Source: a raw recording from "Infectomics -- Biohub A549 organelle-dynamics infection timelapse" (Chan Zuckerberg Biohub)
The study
Live A549 human lung adenocarcinoma cells carrying a fluorescent organelle reporter are imaged over time on Mantis, a combined label-free and light-sheet microscope, uninfected or infected with Zika or Dengue virus. The movies listed with this marker are uninfected or Dengue-infected (MOI 5).

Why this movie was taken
It is one field of an uninfected control well (A1), with no virus or vehicle added, for comparison with infected wells. Top panel: green = TOMM20 (mitochondria). A viral sensor (magenta) is listed, but this well shows only background in it, so its cells appear to lack it. Bottom panel: label-free phase of the same field, one plane. There are 33 frames, 24.9 min apart, from 5 h to 18.3 h after the plate's other wells were infected; 0.168 µm per pixel. Frames 5-6, 13 and 15-16 are empty in the archive and shown black. Fluorescence is a projection that may not span the whole cell depth, shown at gamma 0.7 with fixed contrast; the brightest parts can saturate. Bleaching, drift and focus were not corrected. Fields of one well may overlap. Nobody chose this recording for what it shows; it may be uneventful.

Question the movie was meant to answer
How do the mitochondria and the cells look and behave over these hours without virus?

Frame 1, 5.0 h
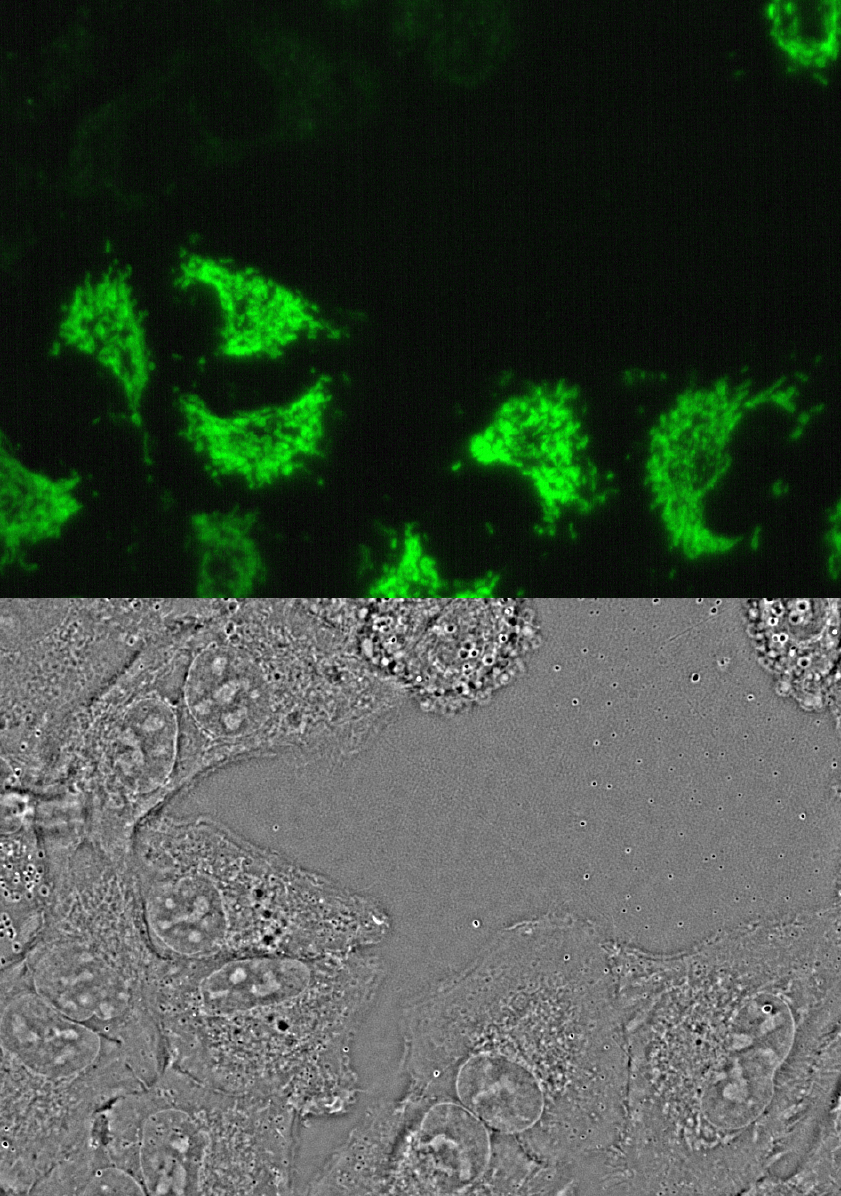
These are A549 lung carcinoma cells, flat epithelial cells that crawl, divide and make loose contacts with their neighbours. TOMM20, a receptor of the outer-membrane import machinery, marks their mitochondria. In mammalian cells generally, motors carry mitochondria along microtubules while fusion and fission reshape them, so their layout reflects cell polarity, metabolism and stress. Dengue is known to remodel mitochondria, for instance by cleaving mitofusins and so impairing fusion (PMC4696832); this uninfected well shows how much they change without it.

At 5 h the cells form a patchy sheet around a large cell-free area. Most are well spread, with smooth-edged interphase nuclei and distinct nucleoli. Their mitochondria are short rods and threads crowded beside the nucleus, with only a few in the thin periphery. Two cells bordering the gap, the upper of the stacked pair at its left and the middle cell, hold this mass between nucleus and free edge, which could reflect front-rear polarity, though migration is not yet shown. The lower stacked cell holds its mass on the opposite side, away from its partner and from the main gap, so mitochondrial position does not simply point to open space. In the rightmost spread cell the mitochondria curve around one side of a long, indented nucleus. One neighbour has a dense mitochondrial clump, perhaps just a thicker region. Some spread cells have almost no TOMM20 signal, probably because reporter expression varies. Two rounded, granular cells at the top could be dividing, poorly attached or dying; one frame cannot say.

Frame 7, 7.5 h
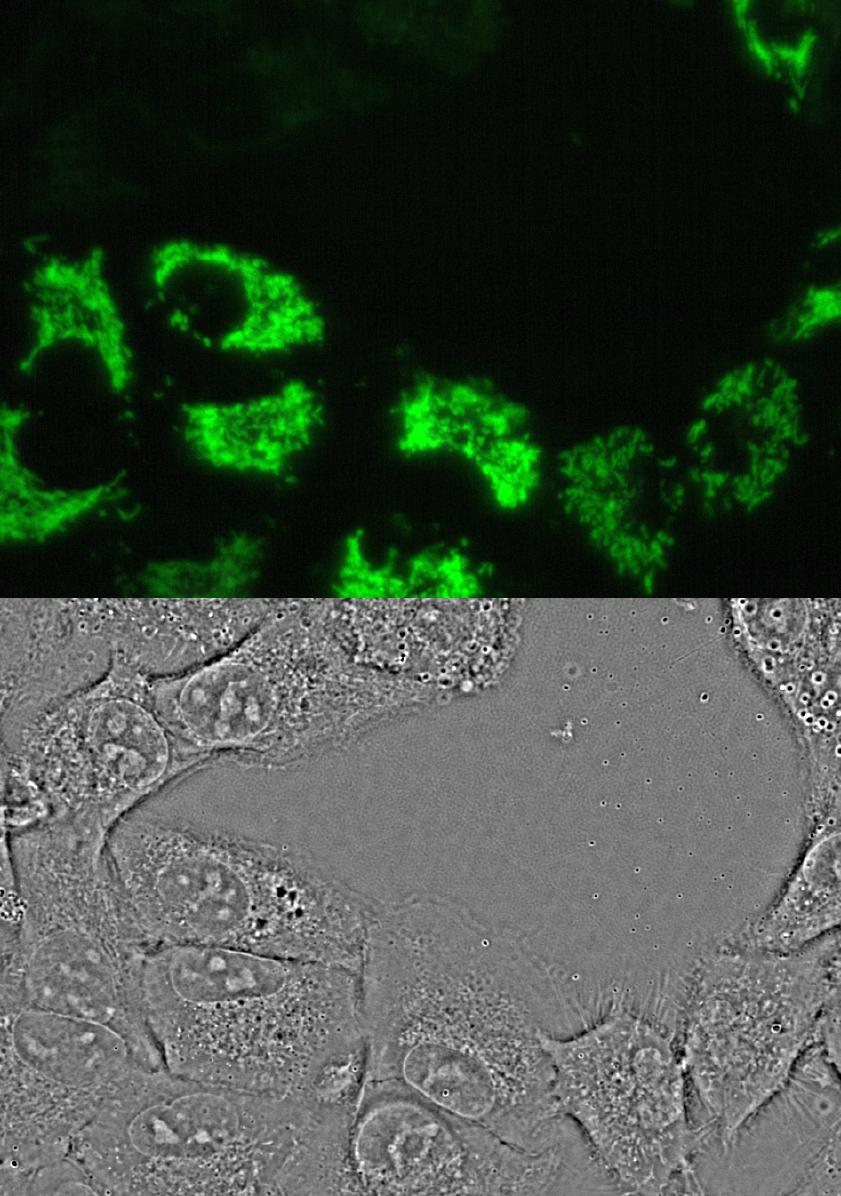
The rightmost spread cell has most likely divided. At 6.2 h it was still flat, with an interphase nucleus ringed by mitochondria; by 7.5 h two smaller cells sit side by side in its place, each with its own cloud of short, separate mitochondria. Fine retraction fibres fringe both, as left when a rounding cell pulls in while still anchored, and neither yet shows a crisp nucleus. Rounding and cleavage fell in the missing frames, but about 75 minutes is enough for mitosis. In other cells, mitotic Drp1 activation fragments mitochondria and helps share them out.

The middle cell pushed a thin lamella across the narrow gap until it met the stacked pair, while its mitochondria stayed beside the nucleus and its dense clump merged into the main mass. In the upper stacked cell, mitochondria now nearly encircle the nucleus. The right-hand granular cell has elongated along the gap and shows a nucleus, arguing against death; its partner stays granular, too long for ordinary mitosis.

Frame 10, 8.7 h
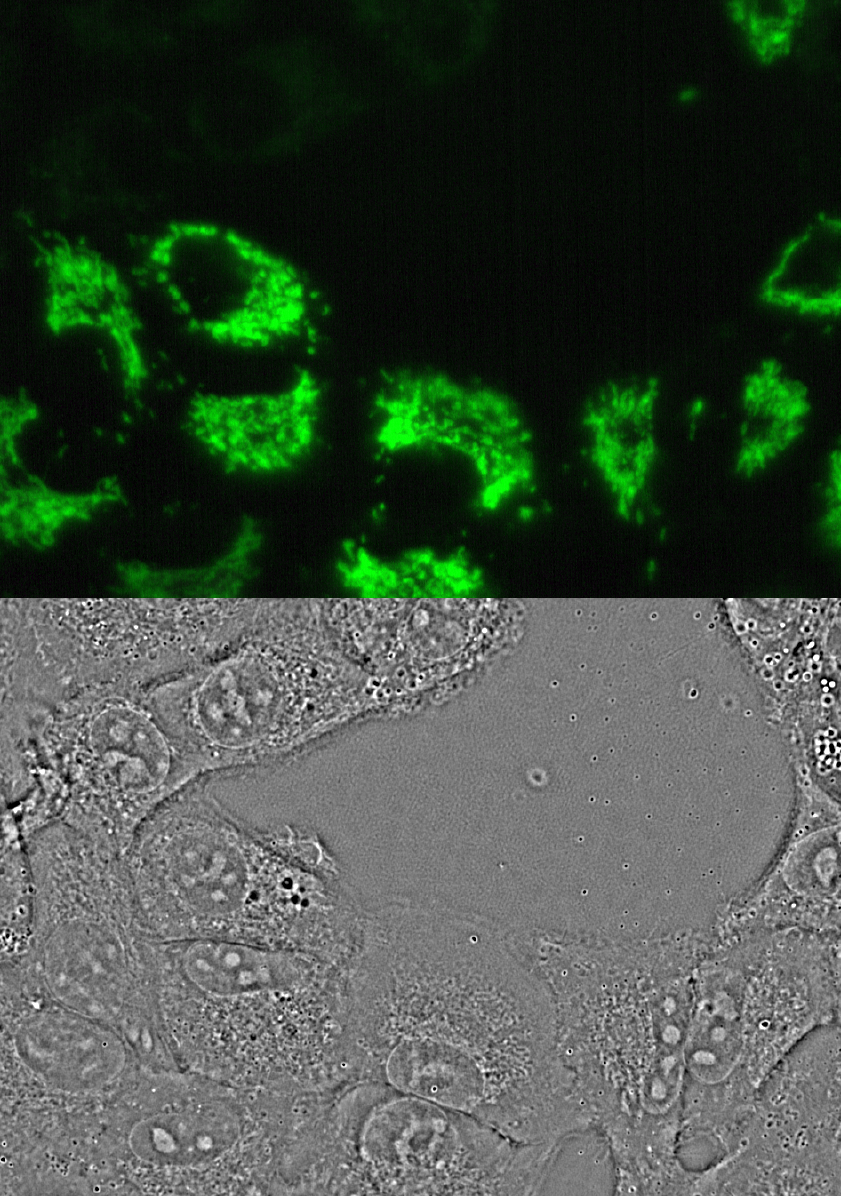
The division is now confirmed: by 7.9 h each daughter has a smooth-edged nucleus with distinct nucleoli, so nuclear envelopes have re-formed and ribosome production is probably restarting. The pair has since re-flattened, replacing the retraction fibres with thin, broad cytoplasm that now meets the middle cell. Their nuclei lie side by side along the shared border, while TOMM20-marked mitochondria gather into a denser mass on the far side of each nucleus, leaving only a few between them. This near mirror image suggests that each daughter rebuilt its microtubule array with similar geometry, although the centrosomes are unlabelled. Both inherited plenty of mitochondria.

The upper stacked cell closed the narrow end of the gap by meeting the cells above it, and raised a ruffle on its remaining free edge by 8.7 h. Its mitochondria now ring the nucleus. The middle cell keeps its mass mainly on the gap side. The persistently granular upper cell now shows a nucleus, which favours a thick interphase cell over mitosis or death.

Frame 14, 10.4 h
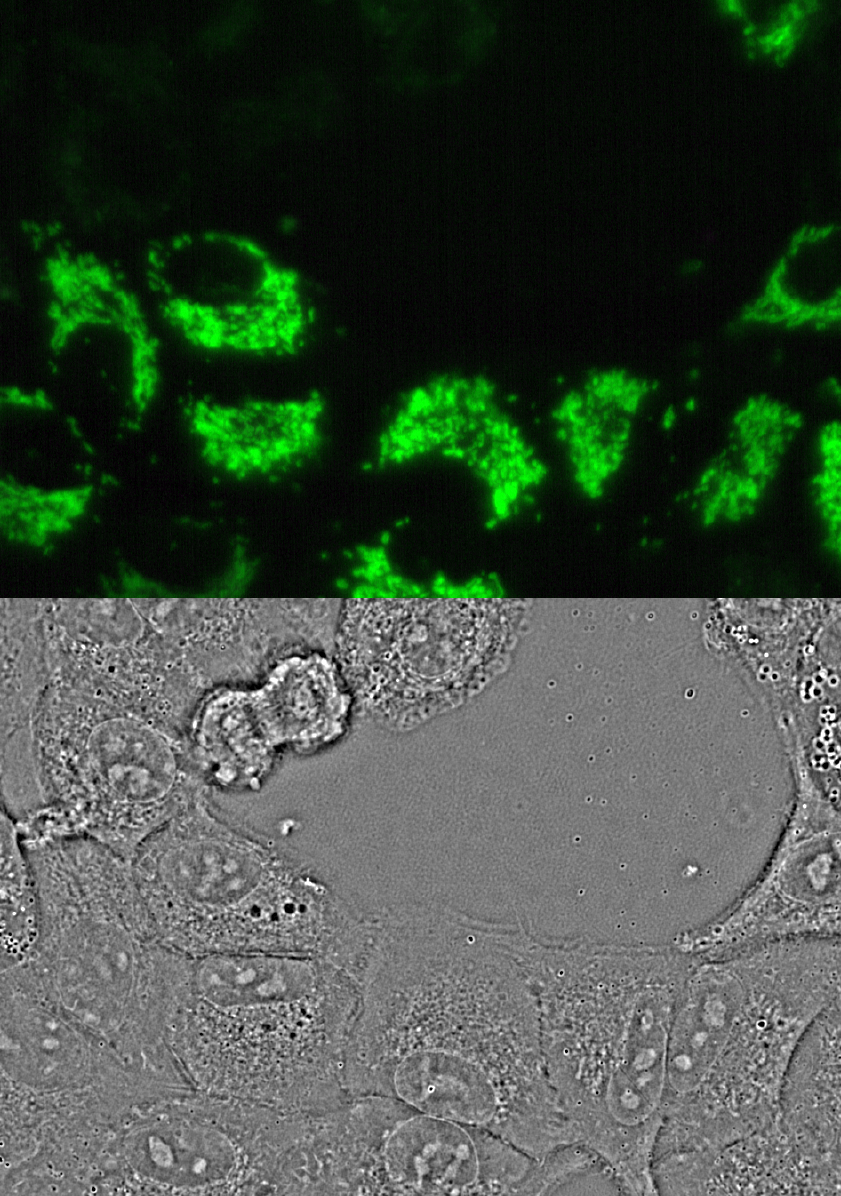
A second cell has divided. The elongated cell along the gap's upper edge was still flat at 9.6 h, with a visible nucleus and nucleoli; by 10.4 h two rounded, textured halves meet at a narrow waist, the look of late cytokinesis. Rounding, chromosome segregation and furrowing all fit within about 50 minutes, probably with an actomyosin ring pinching the cell. Its TOMM20 signal is too weak to follow mitochondrial sharing.

The earlier daughters remain side by side, but their mirror image is loosening: one TOMM20 mass has broadened toward the gap, while the other has shifted away from it. In the upper stacked cell, the mitochondria now form a crescent mostly on the lower neighbour's side of the nucleus, so their position is a poor guide to gap-directed polarity. The right-edge cell sent a strand of mitochondria into a process along the gap at 9.2–9.6 h, perhaps along microtubules, then kept a shorter, wider wedge. The gap shrank only slightly since 8.7 h, but its visible area is already about a fifth smaller than at 5 h, so cells are spreading in from its borders while others divide.

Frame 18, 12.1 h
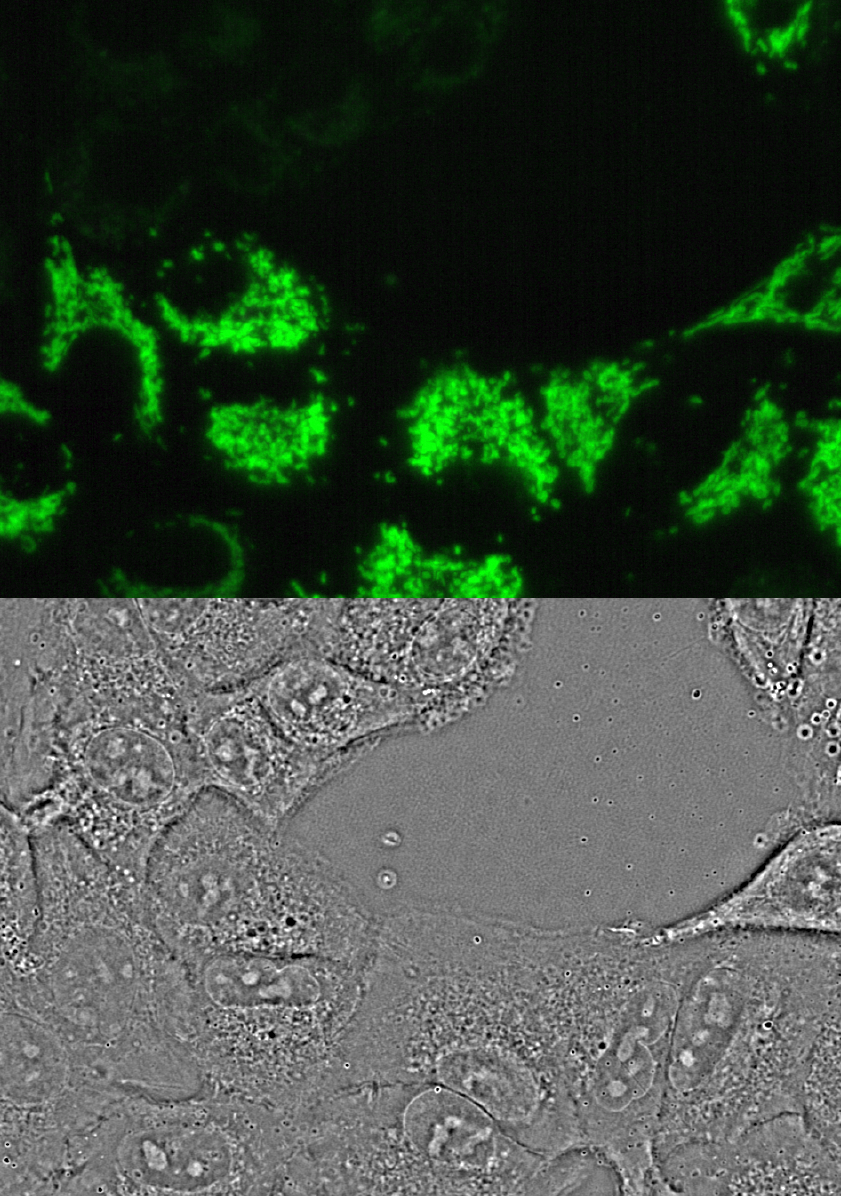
The second division has finished, and both daughters have returned to interphase. By 11.7 h the two rounded halves have flattened into adjoining cells, each with a smooth-edged nucleus and distinct nucleoli, so exit from mitosis and respreading took no more than about 75 minutes, much like the first pair. They span the gap's upper corner with a smooth, concave edge, which suggests actomyosin tension between anchored ends. Their TOMM20 signal remains too weak to judge mitochondrial inheritance.

The right-edge cell is repolarising along the gap: its upper arm has withdrawn, its body looks thicker, and a tapered process now reaches further over its neighbours' border. Long, roughly parallel mitochondrial threads fill this process, probably aligned on microtubules, while other cells keep mostly short rods. The upper stacked cell's mitochondrial crescent has shifted toward the gap. The middle cell's mass now lies close to that of the nearer first-division daughter, but the two remain distinguishable. The softer TOMM20 signal at 11.7 h is focus, since crisp rods return at 12.1 h.

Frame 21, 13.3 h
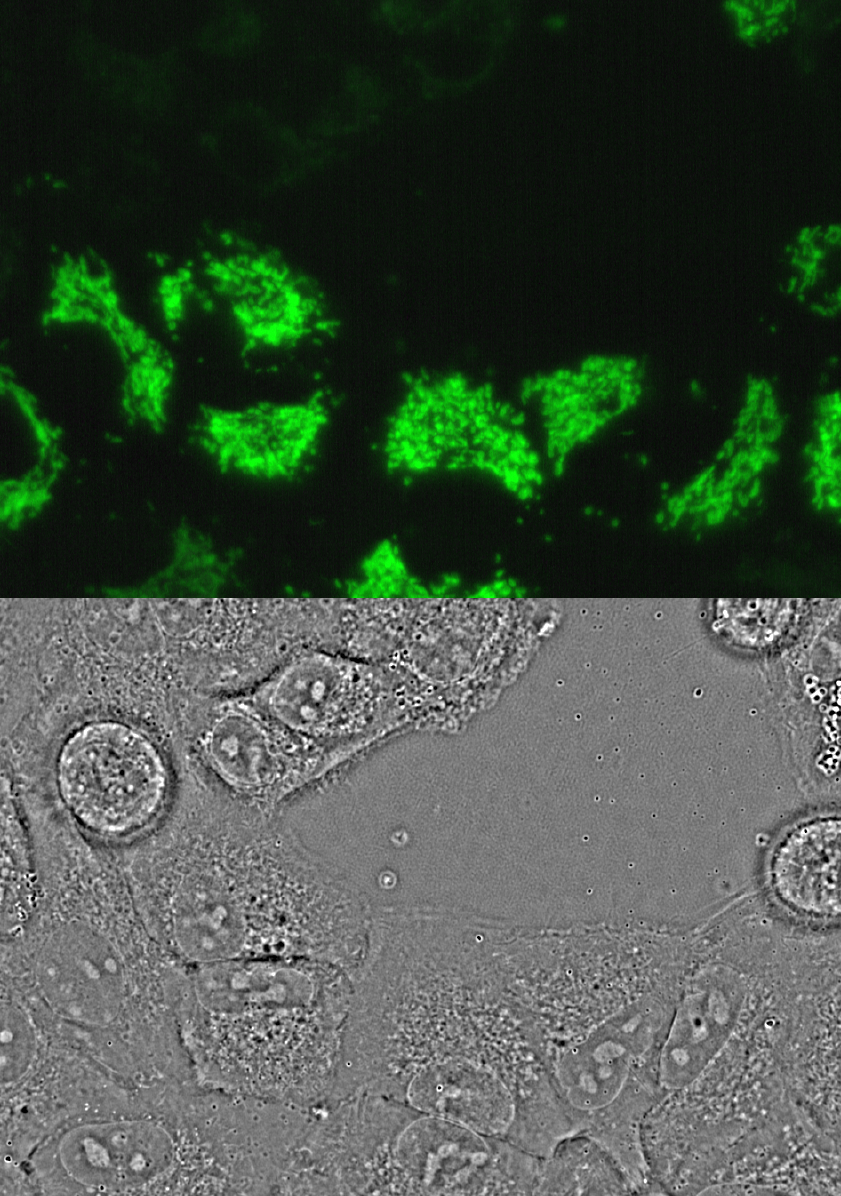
Three cells have rounded up, most likely to enter mitosis: one left of the gap, one at its upper-right corner, and the right-edge cell. All drew in gradually from 12.1 to 12.9 h, then became near-spheres within the last 25 minutes, the left one with no clear nucleus. Mitotic rounding generally combines loosened adhesion, cortical actomyosin tension and osmotic pressure. Smooth outlines without blebs argue against apoptosis, but no chromosomes or furrows are resolved yet.

The right-edge cell still had long mitochondrial threads in its process at 12.9 h; by 13.3 h it holds scattered short pieces around a darker centre, consistent with mitotic fission, though some mitochondria may lie outside the imaged depth. A thin strand marks the withdrawn process, so the "repolarisation" noted earlier was probably partly pre-mitotic retraction.

In the interphase cells, mitochondria only rearrange. The upper stacked cell's crescent has split around the nucleus, and the nearer first-division daughter's mass has shifted toward the gap.

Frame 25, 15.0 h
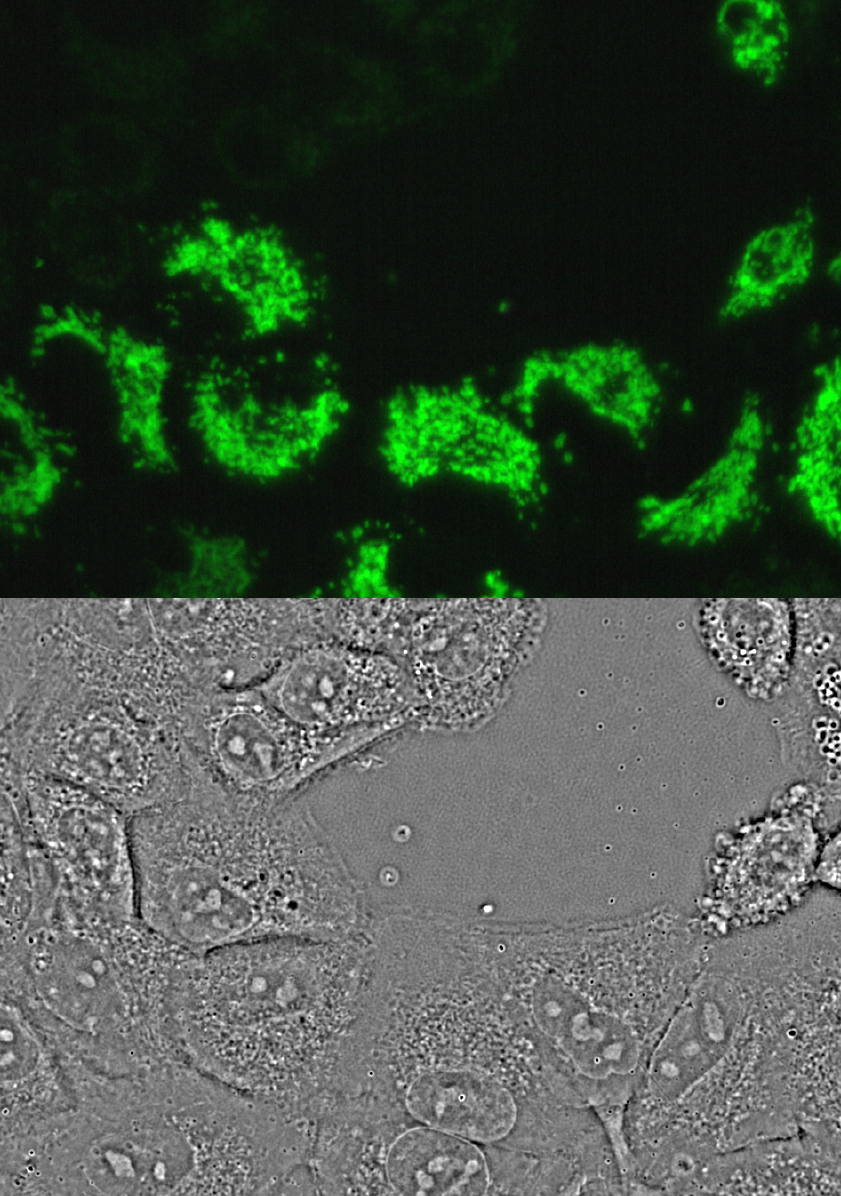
The rounding seen at 13.3 h was mitotic for the left-hand cell: it has split into two rounded halves by 13.7 h. Both daughters then flatten, and by 15.0 h each has a nucleus with nucleoli. Like the first two divisions, furrowing is fast and respreading slower. Its TOMM20 signal is too weak to follow mitochondrial sharing.

The right-edge cell probably divided too. It is smaller by 13.7 h, and from 14.1 h a second cell abuts it at the field's edge. The visible cell is respreading with a ruffled or blebby margin. Its short rods and threads form a ring around the nucleus, then extend into a tapering end, probably along a rebuilding microtubule array. The upper-right cell has regained a nucleus ringed by mitochondria, but no sister is clearly identifiable.

The lower stacked cell stays in interphase and spreads wider, while its compact mitochondrial mass opens into a U beneath and beside the nucleus. The gap remains open.

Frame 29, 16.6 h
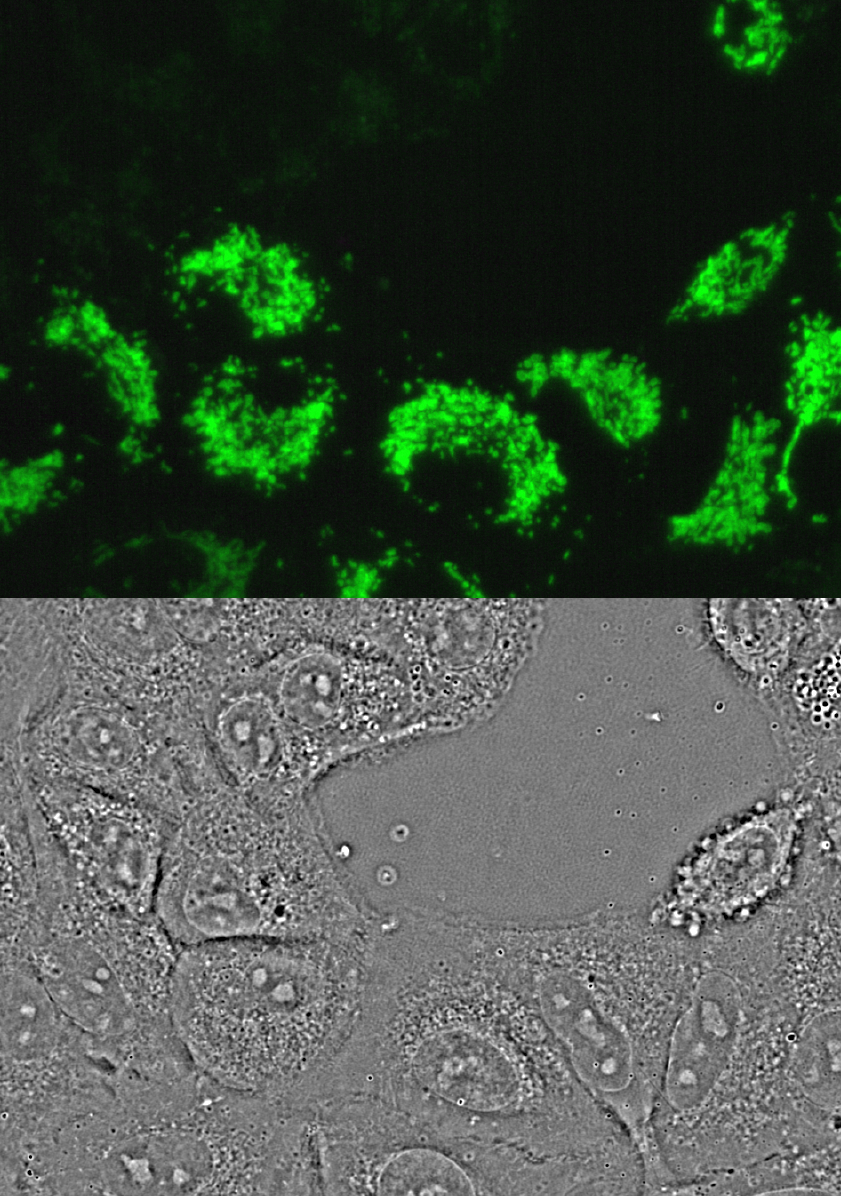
No new division begins in this interval, and the clearest change is nuclear repositioning in the middle cell. Its nucleus moves about 5 µm toward the gap, mostly after 15.8 h, while the neighbouring nucleus it had nearly touched shifts a few micrometres the other way. TOMM20-marked mitochondria, a broad block ahead of the nucleus at 15.0 h, form an arch around it by 16.6 h. The advancing nucleus probably pushes into the mass, or dynein or actomyosin moves both. This shows how organelle layout can change without an obvious change in cell shape.

The right-edge post-mitotic cell elongates into a spindle, its mitochondria tapering at the end facing the gap. Yet its margin is still beaded or blebby over two hours after the probable division, so it respreads more slowly than the earlier daughters. Why is unclear; the margin of the parent cell was already beaded at 11.7 h, before it rounded, so division alone may not explain it, and its intact nucleus and mitochondrial threads argue against death.

Below it, a cell at the field's edge brings its nucleus into view, with a thin mitochondrial strand along one side by 16.6 h. The gap remains open.

